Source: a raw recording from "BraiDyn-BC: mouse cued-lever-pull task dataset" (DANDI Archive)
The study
25 water-restricted, head-fixed mice were trained over 15 sessions to pull a lever with the right forelimb within 1 s of a tone and hold it for water, during wide-field calcium imaging. This is one recording of many, not chosen for its content, and may be uneventful.

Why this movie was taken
It samples training day 10 in awake male VG1-GC#78 (VGluT1-Cre::Ai162, 211 days). GCaMP6s in excitatory neurons reports population calcium, not single cells, through intact skull. Olfactory bulbs top, visual cortex bottom, left hemisphere left. Left panel: blue-excited fluorescence, fixed contrast. Right: blue minus violet dF/F against each pixel's 25th percentile in this clip, -8.0% (black) to +28.7% (white); some vessel signal may remain. Motion-corrected by the authors; 9 raw frames averaged per frame, about 0.3 s each; 0-59.4 s; spatial scale not recorded. Tones (0.2 s), each followed by a successful pull: 3.9, 22.4, 37.3, 47.3 s; water: 4.1, 22.7, 37.6, 47.5 s. Pull bouts: 3.9-7.4, 10.4-11.1, 12.3-12.9, 15.2-16.1, 18.5, 22.6-25.8, 28.4-30.6, 33.1-33.7, 37.5-40.8, 42.1-43.6, 47.4-47.9, 50.0-56.7, 58.8-59.4 s. Lick contacts overlap most bouts.

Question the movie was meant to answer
How does activity across dorsal cortex relate, if at all, to tones, lever pulls, licking, water and body movement?

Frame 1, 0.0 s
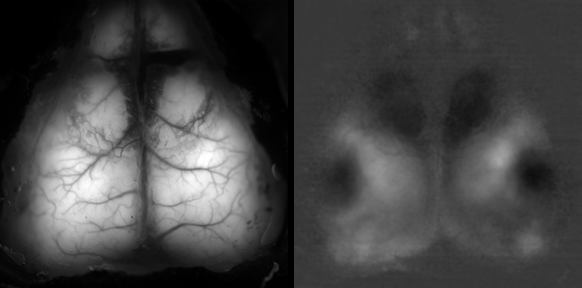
The dorsal cortex of an awake mouse is being filmed through intact skull, from the olfactory bulbs and frontal motor areas back through somatosensory and parietal cortex to visual cortex. Excitatory neurons carry GCaMP6s, which brightens as calcium enters during spiking, so each pixel pools many cells and their processes and lags firing by some hundreds of milliseconds. In rodents generally, motor cortex helps drive skilled forelimb movements, somatosensory cortex receives touch and body feedback, and callosal and thalamic connections help keep the hemispheres in step. The experiment asks how these areas are engaged when a trained, thirsty mouse hears a tone, pulls with the right forelimb and licks for water; a limb command should favour the left hemisphere, whereas licking and arousal should engage both.

Now, almost 4 s before the first tone and outside any recorded pull, the cortex is already active and patterned. Central, probably somatosensory to parietal, territory sits above its clip baseline in both hemispheres, with a hotter focus on the right and weaker elevation along the posterior visual margin. Frontal, probably motor, cortex and a lateral patch on each side lie below baseline. This near-mirror pattern probably reflects spontaneous activity or unrecorded movement such as whisking, although residual blood-volume signal could deepen the dark patches.

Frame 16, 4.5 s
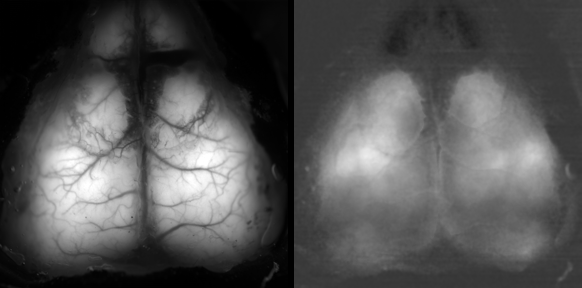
Excitatory activity changes in two steps, and only the second coincides with the task. The opening central activity fades by 0.6 s and parietal patches sink about 6% below baseline in both hemispheres by 1.2 s. Visual cortex is slower: it stays raised to 1.2 s, left above right, and fades by 1.5 s. Frontal, probably motor, cortex and lateral strips, probably face or whisker somatosensory, then climb through 3.6 s. This rise precedes the tone and recorded pull, so neither can have started it. The load sensor reads only a fifth of its session average over 0-4 s and no licks are recorded before 4.0 s, so arousal, whisking or preparation is more plausible than gross body movement. The olfactory bulbs dip over the same period, perhaps with altered sniffing.

Between 3.6 and 4.5 s, spanning tone, pull, first licks and water, most of dorsal cortex brightens and the parietal patches fill in. The left hemisphere's strongest focus lies closer to the midline than the right's, roughly where forelimb somatosensory cortex is expected, which fits feedback or command for the right limb. The broad bilateral component probably reflects licking, body movement and arousal, but these near-simultaneous events cannot be separated in one trial.

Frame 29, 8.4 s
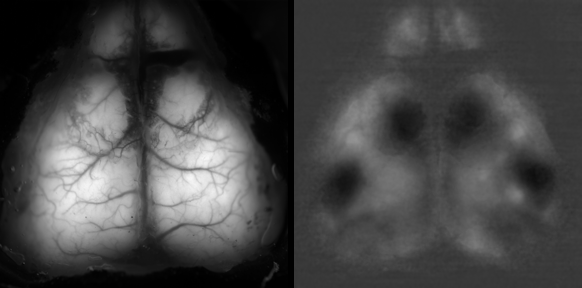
As the pull bout continues to 7.4 s, excitatory activity narrows from a broad response to paired central territories, probably limb and trunk somatosensory cortex. Frontal cortex falls between 4.5 and 5.7 s, while these patches stay near 20% above baseline until about 6.6 s, dim by 7.8 s and largely fade by 8.4 s. That course fits sustained body feedback followed by decay of the slow indicator. Lick contacts stop at 7.3 s with the bout, so licking could equally set it. The left keeps a compact anterolateral focus, plausibly right-forelimb cortex, but the bilateral patches imply more than a one-limb signal.

Medial frontal and lateral, possibly whisker, areas sink below baseline in both hemispheres, most deeply at 8.4 s (4-5%). Reduced firing after engagement is plausible, but the uncorrected fluorescence there returns only to about or slightly below baseline, so much of the apparent depth comes from the blood-flow correction. The anterolateral rim instead fluctuates and rises again, possibly with orofacial movement. The olfactory bulbs switch from below to above baseline by 5.1 s, possibly through sniffing.

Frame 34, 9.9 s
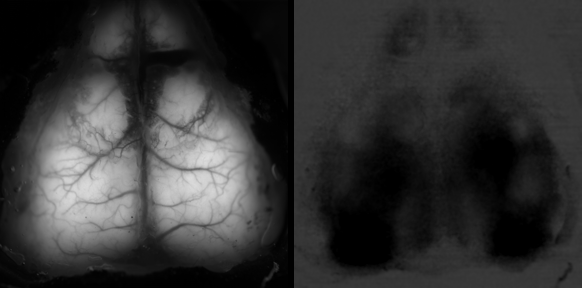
In the gap between pulls, excitatory activity is withdrawn across dorsal cortex, roughly from back to front. Visual cortex falls first, on the left slightly ahead of the right, and both sides are deeply below baseline by 9.3 s. Central somatosensory and parietal territory follows by 9.6 s, and at 9.9 s the drop is broad and about equally deep in both hemispheres. This order suggests a travelling lull in shared drive, perhaps quiet wakefulness: no recorded event marks its onset, and the load sensor averages only a fifth of its session mean over 8-10 s.

The earlier lateral and medial frontal troughs largely fill within 0.3-0.6 s, which argues against slow blood volume as their main cause. A compact focus in the anterolateral rim, probably orofacial cortex, meanwhile holds on both sides at about 12% above baseline to 9.3 s, then collapses to baseline by 9.9 s. It may have tracked brief mouth or whisker movement, though no licks are recorded here. The olfactory bulbs fall from above to slightly below baseline, so a widespread arousal or breathing component remains possible.

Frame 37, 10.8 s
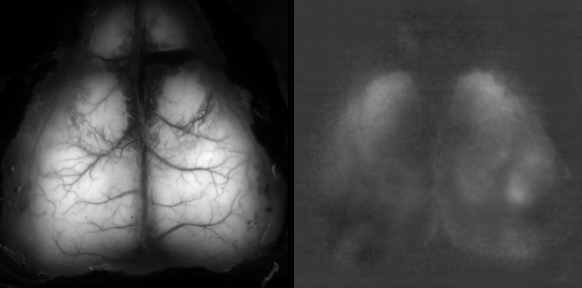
Excitatory activity returns front to back as the mouse enters a pull made without a tone (10.4-11.1 s). Anterolateral frontal cortex, probably motor and orofacial, rises on both sides by 10.2 s while central and visual cortex remain below baseline. This is at or just before pull onset, and the indicator lags firing, so preparation or a shared movement and arousal drive is more plausible than feedback from the limb. By 10.5 s the activity has spread through frontal cortex, and by 10.8 s the central somatosensory troughs have filled, perhaps with body feedback.

The frontal response is nearly symmetrical, with no clear left-hemisphere bias for the right limb. Instead, a compact focus in right posterolateral cortex, already visible from 7.8 to 8.7 s and lost in the lull, returns at 10.5 s and sharpens by 10.8 s. It is probably whisker cortex, which would suggest left-whisker movement or contact. Right visual cortex also recovers ahead of the left. The quick rebound favours a transient neural lull over slow blood-volume change, though the bulbs' recovery leaves a breathing contribution possible.

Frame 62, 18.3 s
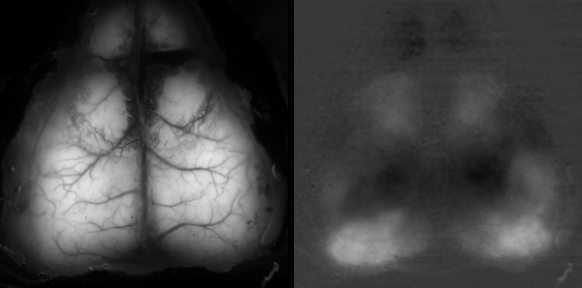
Excitatory activity gathers in central somatosensory cortex around two brief untoned pulls, the second opening with a strong frontal and lateral burst, then shifts to visual cortex. The central patches are already raised at 12.0 s, before the 12.3 s pull, with no licks recorded since 11.1 s, so neither can explain them; posture or the preceding pull could. Just after it, at 13.2 s, activity is stronger and broader, and it has mostly faded by 14.4 s. At 15.3 s, as the next pull starts, medial frontal and lateral, probably whisker, cortex jump from near baseline to about 8-15% on both sides, stronger on the right, while central cortex is barely raised. This burst drops within 0.6 s as the central patches take over by 15.9 s. Command, whisking or arousal at movement onset could drive the first phase and body feedback or licking the second. The forelimb-like focus is stronger on the right after both pulls, opposite to what a right-limb command predicts, so left-limb bracing or body movement is plausible.

By 17.1 s visual cortex is rising, and at 18.3 s it is 14-15% above baseline on both sides while central cortex is 4-5% below, 0.2 s before another pull. This probably marks a change of behavioural state or spontaneous visual activity, as no visual stimulus is recorded. Unlike the 9.9 s lull, it is a redistribution rather than a shared withdrawal.

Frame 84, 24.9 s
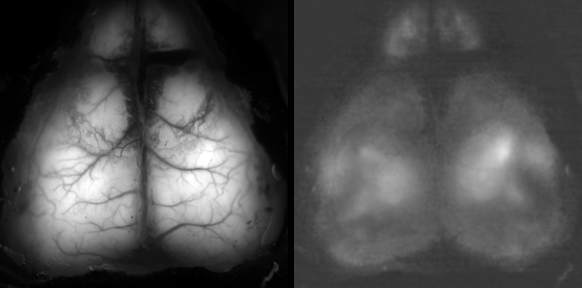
The second rewarded trial repeats the first one's sequence: a broad excitatory response, then sustained central activity. After the brief 18.5 s pull, with licks to 19.4 s, central cortex rises as visual activity wanes and is still strong at 20.4 s without recorded pulling or licking, so neither is needed moment by moment. Frontal and anterolateral cortex then withdraw on both sides, 4-6% below baseline at 21.0-21.3 s, while the olfactory bulbs stay about 8% above it. At 21.6 s anterolateral frontal cortex is modestly raised, but forelimb and central territory stays low through 22.2 s, just before the tone.

By 22.8 s, just after tone, pull onset and water, activity has spread across both hemispheres. It concentrates in paired central somatosensory territory by 23.7 s and persists at 24.9 s as pulling and licking continue. Repetition strengthens a task link, probably combining body feedback, licking and arousal, but cannot separate them.

A compact left forelimb-like focus again appears at onset, matching the right at 22.8-23.1 s; by 23.7 s the right is much the stronger (19% against 11%). Left-sided engagement for the right limb may thus be brief, and left-paw bracing is plausible for the later right bias. Left medial frontal cortex dips to 24.3 s but recovers by 24.9 s, mid-bout.

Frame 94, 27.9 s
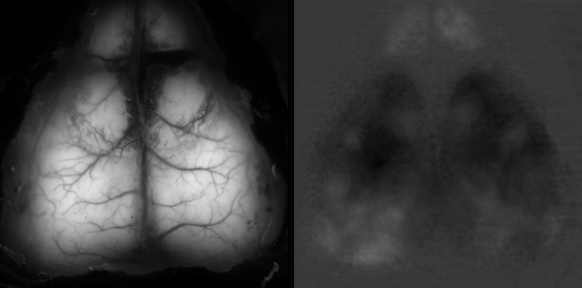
Excitatory activity outlasts the rewarded pull, then withdraws from front to back. The paired central patches and the stronger right forelimb-like focus hold to the bout's end at 25.8 s. At 26.4 s, with no pull or lick contact recorded, frontal and lateral cortex brighten on both sides and a streak strengthens in left posterolateral, possibly whisker, cortex. Indicator decay alone cannot produce a rise, so a new drive is likely, such as paw release, whisking or a posture change.

By 27.0 s medial frontal cortex and the right focus have dropped sharply, while the central patches, probably trunk or hindlimb, and the anterolateral rim fade more slowly. This separates the forelimb-like signal from the central one. By 27.9 s frontal and central cortex are below baseline, deepest on the left, and left visual cortex is modestly raised.

This resembles 18.3 s, again about half a second before an untoned pull, though visual activity is weaker and left-biased. The direction reverses that at 9.9 s, so lulls follow no fixed path. The bulbs dim too, leaving breathing or vascular contributions possible.

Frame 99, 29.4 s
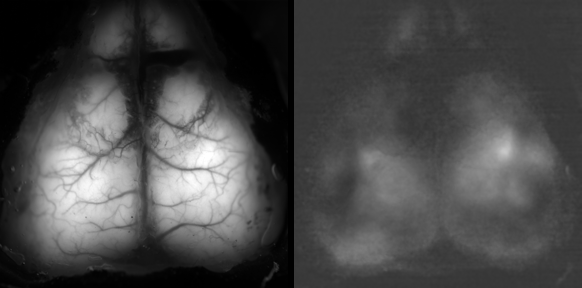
Excitatory activity rebounds around the untoned pull that starts at 28.4 s, repeating the broad-then-central sequence of the rewarded trials. The frontal and central troughs first deepen at 28.2 s. By 28.5 s frontal and lateral cortex have refilled while the central troughs persist, and by 28.8 s most of dorsal cortex is raised. A tone or new water delivery is therefore not needed for this sequence; movement, licking or arousal could suffice. Frontal cortex again recovers ahead of central cortex, as at 10.2-10.8 s, but the pull falls too close to the rise to separate command from feedback.

From 29.1 to 29.4 s the central patches strengthen, probably with body feedback, as medial frontal cortex fades, especially on the left. The right forelimb-like focus sharpens far above its left counterpart, again favouring left-paw bracing or whole-body posture over a purely right-limb command. Left visual cortex stays raised throughout, suggesting a drive partly independent of the pull.

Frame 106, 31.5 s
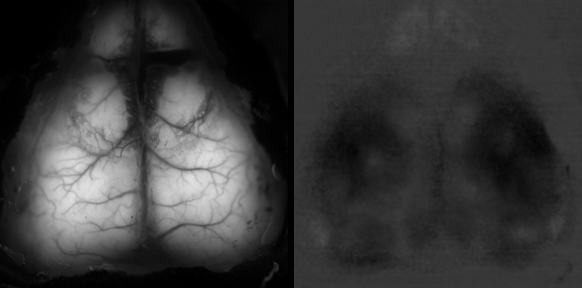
Excitatory activity builds through the middle of the untoned pull, then withdraws across dorsal cortex in both hemispheres. From 29.4 to 30.0 s frontal, lateral and left visual cortex and the olfactory bulbs brighten around the central patches. The right forelimb-like focus stays strongest to 30.0 s but has dimmed by 30.6 s, as the bout ends, so it probably follows a movement or posture phase that finishes around then.

Frontal activity has faded by 30.9 s while the paired central patches persist. Lateral, probably whisker, and medial frontal areas fall below baseline by 31.2 s, and the trough is broad and deepest laterally at 31.5 s. With so slow an indicator, firing probably dropped around the pull's end, suggesting loss of shared drive as movement stopped.

Visual cortex shows no broad rise, unlike 18.3 s, and no pull follows until 33.1 s, so these lulls do not reliably precede pulling. The bulbs fade but stay slightly raised, arguing against a purely field-wide vascular or motion effect.

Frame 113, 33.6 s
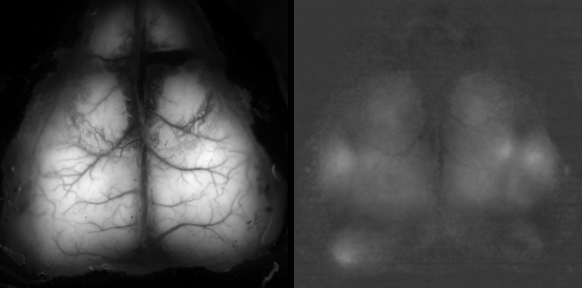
Excitatory activity reorganises before the next untoned pull, then spreads as it begins. From 31.8 to 32.4 s visual cortex sinks deeply below baseline on both sides, the opposite of the visual rise before the 18.5 s pull. Paired medial frontal patches, probably secondary motor cortex, meanwhile brighten and stay raised through 33.0 s. They lead the 33.1 s pull by about a second, so its feedback cannot drive them; preparation fits, but so do arousal or unrecorded movement. Their symmetry gives no sign of a right-limb command.

By 33.3 s activity has broadened through frontal, central and lateral cortex. At 33.6 s paired lateral foci sharpen, probably whisker or face cortex engaged by whisking or contact, and the right forelimb-like focus returns as medial frontal activity eases. A left posterolateral visual focus, faint at 33.0 s, strengthens with little right counterpart, suggesting a partly separate, one-sided drive. The bulbs had already dipped by 31.8 s, so their independence from the 31.5 s lull was brief.

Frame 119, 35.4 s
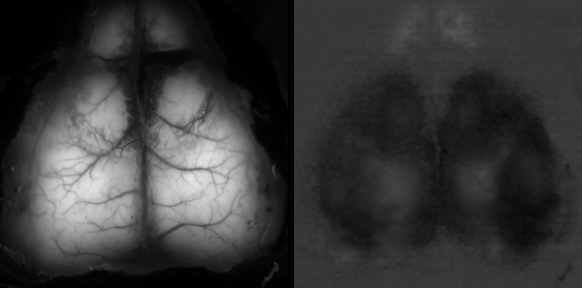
Excitatory activity passes from lateral, probably whisker, cortex to the paired central patches as the brief untoned pull ends, then withdraws. The lateral foci and left visual focus fade from 33.9 s, while the central patches strengthen to about 34.2-34.5 s, after the last lick at 33.6 s and the pull's end at 33.7 s. Indicator lag could explain part of this rise; paw return or posture adjustment may prolong it, whereas no further licking is recorded. The right forelimb-like focus stays near its peak to 34.5 s, some 0.8 s after release, and is fading at 34.8 s. At the 30.6 s release it was already fading, so it does not simply switch off with the lever.

Medial frontal cortex sinks to baseline by 34.5 s and right posterolateral cortex below it by 35.1 s. At 35.4 s the withdrawal is broad and bilateral, with central activity weakly preserved, again suggesting lost shared drive. The olfactory bulbs brighten abruptly at 34.2 s and stay raised through 35.1 s as frontal cortex falls. Altered sniffing could do this, and the opposite courses argue against one field-wide artifact, although regional vascular effects remain possible.

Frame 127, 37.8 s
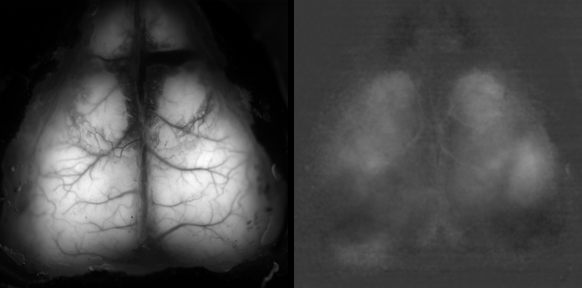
Excitatory activity falls into a deep lull, then rebounds from the front as the third rewarded trial begins. The central patches fade by 35.7 s. At 36.3 s anterolateral frontal cortex, probably motor and orofacial, brightens on both sides with a right lateral, probably whisker, focus. This burst precedes the tone by a second and no pull or lick accompanies it, so whisking is plausible. Frontal activity collapses by 36.6 s, and at 36.9 s lateral and posterior cortex are deeply below baseline, so successful pulling does not require sustained activation beforehand. Medial frontal cortex, probably secondary motor, already begins to recover at 36.9 s and is 4-6% above baseline at 37.2 s, around tone onset; its start is too early for the tone or pull to cause it, so spontaneous arousal or anticipation could.

By 37.5 s, just after the tone and around pull onset and water, frontal cortex and the right lateral focus are strongly raised while posterior cortex still lags. At 37.8 s activity spreads backward. The left's main focus again lies closer to the midline than the right's, as at 4.5 s, reviving a possible right-forelimb contribution at trial onset. The bulbs fall below baseline as frontal cortex rises, arguing against one field-wide artifact.

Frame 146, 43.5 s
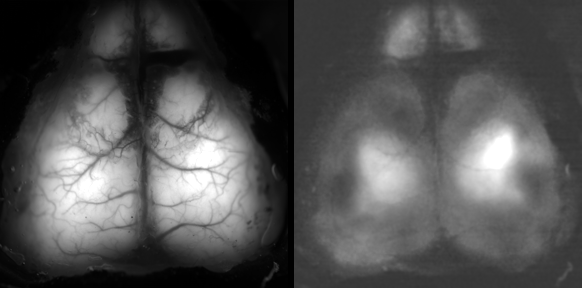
The third rewarded trial repeats the shift from broad to central excitatory activity, but this time the central activity bridges two pulls. Frontal cortex fades by 38.7 s as the paired central patches, probably trunk and limb somatosensory cortex, take over and build to the bout's end at 40.8 s. They weaken but remain about 15% above baseline at 41.7 s. No pull or lick contact is recorded then, so body movement or a held posture probably sustains them; the load sensor is above its session average. At 42.0-42.3 s, as the untoned pull begins, frontal and anterolateral cortex refill on both sides, probably with renewed movement or arousal, then ease by 42.6 s.

The right forelimb-like focus is strong at 40.8 s and dims between pulls. At 42.3 s the left counterpart nearly matches it (23% against 26%), but the right reaches the display limit by 43.5 s while the left stays near 21%. Left-sided engagement around pull onset is therefore brief, and left-paw bracing remains plausible.

Medial frontal cortex stays within about 1-2% of baseline to 41.7 s while central cortex is strongly active, suggesting selective engagement of body-related cortex rather than clear frontal suppression. The bulbs brighten by 39.6 s, dim at 42.6 s and recover, perhaps with sniffing.

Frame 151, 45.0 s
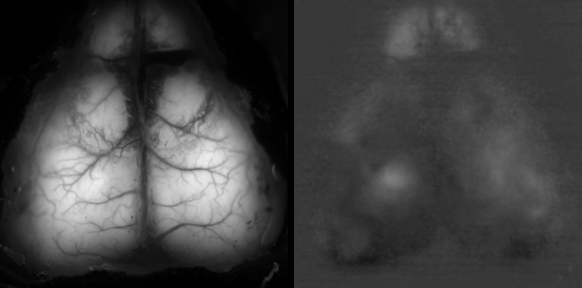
Excitatory activity withdraws after the untoned pull ends at 43.6 s, but its two strongest foci switch off separately. The right forelimb-like focus stays near its peak at 43.8 s, drops by 44.1 s and has halved and lost its compact form by 44.4 s, as expected if drive from a movement or braced posture stopped close to release and the indicator then decayed. Left central activity instead contracts to a compact patch, probably trunk or hindlimb cortex, that stays distinct to 44.7 s and dims by 45.0 s. Because this initially weaker patch outlasts the brighter right focus, simple decay is unlikely; continued right-body feedback, perhaps from a posture adjustment, is plausible.

Medial frontal and lateral, probably whisker, cortex are the first to reach baseline. At 44.4 s they are dark islands within still-active surroundings, about 1% below baseline on the left and at or above it on the right. They lose contrast as surrounding activity falls, so the decline is not uniform. Visual cortex sinks last, with its posterior margin below baseline at 45.0 s. The bulbs also dim, so breathing or vascular effects may contribute.

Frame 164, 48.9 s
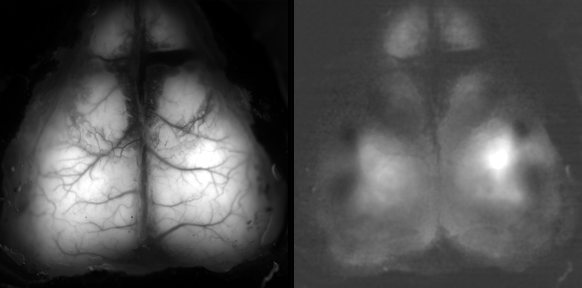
The fourth rewarded trial repeats the broad-then-central excitatory sequence, but this pull lasts only 0.5 s and the response keeps growing after release. The left central patch first fades by 45.6 s, as a left posterolateral visual focus flares briefly, followed by a right one at 46.2 s. By 46.5-46.8 s anterolateral frontal cortex is raised on both sides while forelimb and central territory sinks into paired troughs, deepest at 47.1 s, just before the tone. The tone cannot cause this pattern; anticipation or whisking could, and no licks are recorded.

At 47.7 s, during the pull, activity is broad and modest. The central patches emerge by 48.3 s, and the right forelimb-like focus becomes intense by 48.9 s, a full second after the bout ends. Indicator lag probably cannot explain all of that growth. Lick contacts continue without a gap to 49.8 s and body load is above average, so licking with its accompanying body movement, or left-paw use, is more plausible than pulling. Visual cortex and the bulbs also brighten, suggesting added arousal or sniffing, with a possible vascular contribution.

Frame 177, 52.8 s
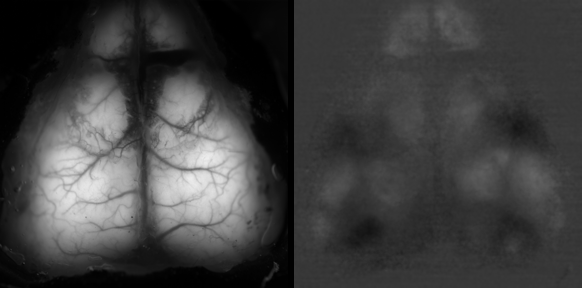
Central excitatory activity collapses in mid-pull, separating it from lever holding. The right forelimb-like focus stays intense from 48.9 to 50.1 s, mostly between bouts but with lick contacts to 49.8 s, so licking, posture or left-paw use probably sustains it. After the untoned pull begins at 50.0 s, this focus narrows by 51.0 s while anterolateral frontal cortex refills, consistent with a change of movement or posture.

The central patches fade through 52.2 s and are only faintly raised at 52.8 s, although the bout continues to 56.7 s. Lick contacts stop at 51.3 s and body load drops to about a third of its session average over 52-54 s. This weakens the earlier idea that the patches track sustained pull feedback; they follow movement or licking better, falling when the body is still.

Visual cortex, raised to 50.1 s, sinks by 51.6 s, deepest on the right. At 52.8 s anterolateral cortex is near or below baseline, while lateral, probably whisker, cortex has become weakly raised, so activity redistributes as it wanes. The bulbs flare at 49.5-50.1 s, most on the left, while frontal cortex is low, perhaps with sniffing.

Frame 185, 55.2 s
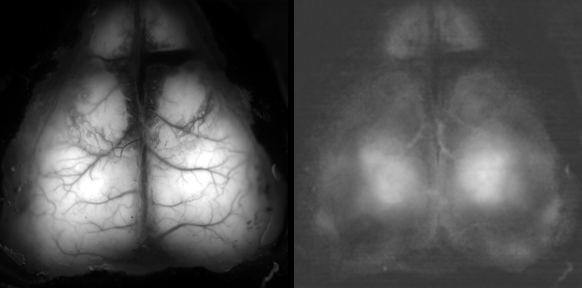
Excitatory activity sinks into a deep lull, then surges without a new pull, tone or water, all within the bout that began at 50.0 s. Anterolateral cortex falls further by 53.1 s while a weak right central patch persists. Visual cortex is deeply below baseline on both sides by 53.7-54.0 s, and central cortex joins it. Frontal and lateral, probably whisker, cortex recover slightly by 54.3 s. By 54.6-54.9 s frontal, lateral and central cortex are raised while visual cortex lags, and by 55.2 s the central patches intensify as the frontal and lateral rise eases.

The broad-then-central sequence therefore needs neither lever onset nor reward. The surge does coincide with a burst of licks, 54.3-55.3 s, and a rise in body load, so licking and the movement that goes with it are its likeliest drive. The central response is now nearly symmetrical, favouring whole-body engagement over one limb. Raw fluorescence brightens in the same patches, supporting a calcium rise, but vessels also stand out, so blood volume or slight brain motion may contribute. The bulbs stay at or slightly above baseline through the lull, so it was not field-wide.

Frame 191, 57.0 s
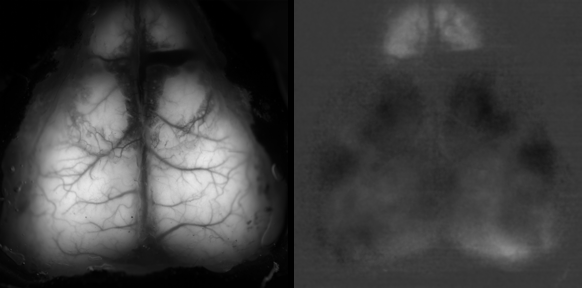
Central excitatory activity peaks and decays while the lever is still being pulled, so it again follows something briefer than the hold. The paired patches, probably trunk and limb cortex, peak near 55.5 s, with the right slightly stronger, then fade smoothly on both sides to about baseline by 57.0 s. Most of that loss precedes the bout's end at 56.7 s, whereas the peak falls just after the last lick at 55.3 s. The pace fits drive tied to that lick burst or its body movement stopping then, with GCaMP6s clearing afterwards. The vessel outlines seen at 55.2 s vanish by 55.5 s while the patches stay bright, so those outlines were probably slight brain motion and the patches real calcium.

Frontal cortex falls below baseline from 56.4 s, and lateral, probably face or whisker, troughs deepen on both sides by 57.0 s, around release. Right posterior visual cortex instead rises from 55.8 s and persists with little left counterpart, suggesting one-sided visual input or spontaneous activity. The bulbs also stay raised, perhaps through sniffing, so the lull is again regional.

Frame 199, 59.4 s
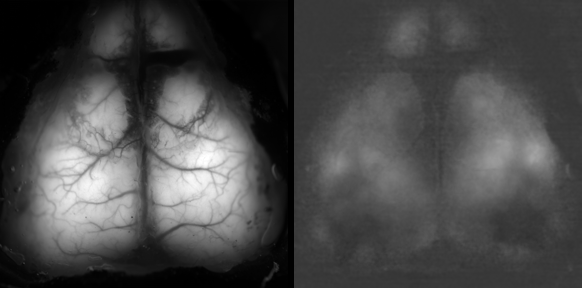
Excitatory activity reorganises into a midline-and-lateral network before the last untoned pull, then repeats the broad-then-central sequence. Frontal and lateral troughs are deepest at 57.3 s while visual cortex is raised, right above left. By 58.2 s, 0.6 s before the 58.8 s pull, paired medial frontal patches, probably secondary motor cortex, and lateral, probably whisker, areas rise together. At 58.5 s posterior midline cortex, probably retrosplenial, joins them on both sides as central and visual cortex sink. Pull feedback cannot start this pattern; whisking, arousal or preparation could. It resembles the medial frontal lead before the 33.1 s pull, but other pulls lacked it, so it is not obligatory.

By 59.1 s frontal and lateral activity is broad, and by 59.4 s central patches and lateral foci dominate as medial frontal cortex eases, stronger on the right. Across the clip, this sequence recurs with and without tone or water and can fade during pulling, favouring movement, licking and arousal over lever holding alone.

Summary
Excitatory neurons across dorsal cortex switch between a few largely bilateral patterns, reported by GCaMP6s with a lag. The commonest sequence begins with broad frontal and lateral activation, then narrows to paired central patches, probably trunk and limb somatosensory cortex. Averaged over all 13 pull-bout starts, frontal and lateral cortex peak about 0.3-0.6 s after onset and the forelimb-like and central patches at 1.2-1.5 s. The sequence appeared in all four rewarded trials, with untoned pulls (15.3-16.2, 28.4-31, 58.8-59.4 s) and mid-hold at 54.6-57.0 s. Callosal connections and body-wide feedback probably help keep the hemispheres similar; in other mice ongoing activity is also largely bilateral (PMC6510533).

Between these episodes, activity withdrew broadly (9.9, 31.5, 36.9 s) or moved elsewhere: to visual cortex as central cortex fell (18.3 s), or to medial frontal, lateral and probably retrosplenial cortex (58.2-58.5 s). Single areas could also separate from the shared pattern, such as the right forelimb-like focus (43.5, 48.9 s) and a left central patch that outlasted it (44.7 s). Area names are inferred from position, and some vascular signal may remain.

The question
The movie answers this partly. Broad activation accompanied every rewarded trial, but it also arose without tone or new water (28.8, 54.6-54.9 s), so neither is required. Lever holding does not explain it: central activity grew after release (48.9 s) and collapsed mid-pull (52.8, 57.0 s). In this clip the central patches follow recorded licking (correlation about 0.8) better than pulling (about 0.6): licks continued to 49.8 s as activity grew, stopped at 51.3 s before it collapsed, and returned at 54.3-55.3 s with the surge. They also follow body load (about 0.65). Licking is not required either: in a resting recording of this mouse, with no pulls or licks, the same patches rose strongly with body load (about 0.9), and on training day 7 load again fitted better (0.84-0.91) than licking (0.4-0.55). Body movement is therefore the best common account of the central patches. Frontal and lateral activity tracked load poorly and may reflect whisking, arousal or movement onset.

Activity before pulls showed no consistent preparatory rise. Medial frontal cortex sometimes led (32.1-33.0, 58.2 s), but in the second before most pulls central and visual cortex were near or below baseline. Mice elsewhere also tend to move less before self-initiated pulls (PMC9671502). Tone, pull, licking and water nearly coincide, the load sensor gives only 2-s averages, and no paw, whisker or pupil measurements are supplied, so causes cannot be separated.

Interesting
1. The forelimb-like focus was usually stronger on the right, opposite to expectation for a right-limb pull (24.9, 43.5, 48.9 s). The left instead led in the first trial (4.5-6.9 s) and matched the right at onset in the second and third. The right bias recurs in this mouse on day 7 but is slight at rest, which argues against uneven optical access and for something done during the task, such as left-paw bracing. The asymmetry is clear, its cause uncertain. Test with paw video, sensory mapping of both paws, and training of the other limb.

2. Visual cortex usually rose and fell with central cortex but sometimes opposed it (18.3 s) or activated mainly on one side (left, 33.6 s; right, 56.4-57.0 s). This could reflect a state change, eye movement or uncontrolled light. I am confident of the patterns, not of the cause. Test with pupil and eye tracking, in darkness and controlled light.

3. The bulbs mostly brightened with central cortex (correlation about 0.7), yet stayed raised while frontal cortex was at or below baseline (21.0-21.3, 34.5-34.8, 49.5-49.8, 56.4-57.0 s). The swings are as large before blood-flow correction, so the correction does not create them. Sniffing is a plausible drive, since bulb output in awake mice follows sniff timing (PMC3610170); confidence is moderate. Test with nasal airflow recording and a calcium-insensitive fluorophore control.

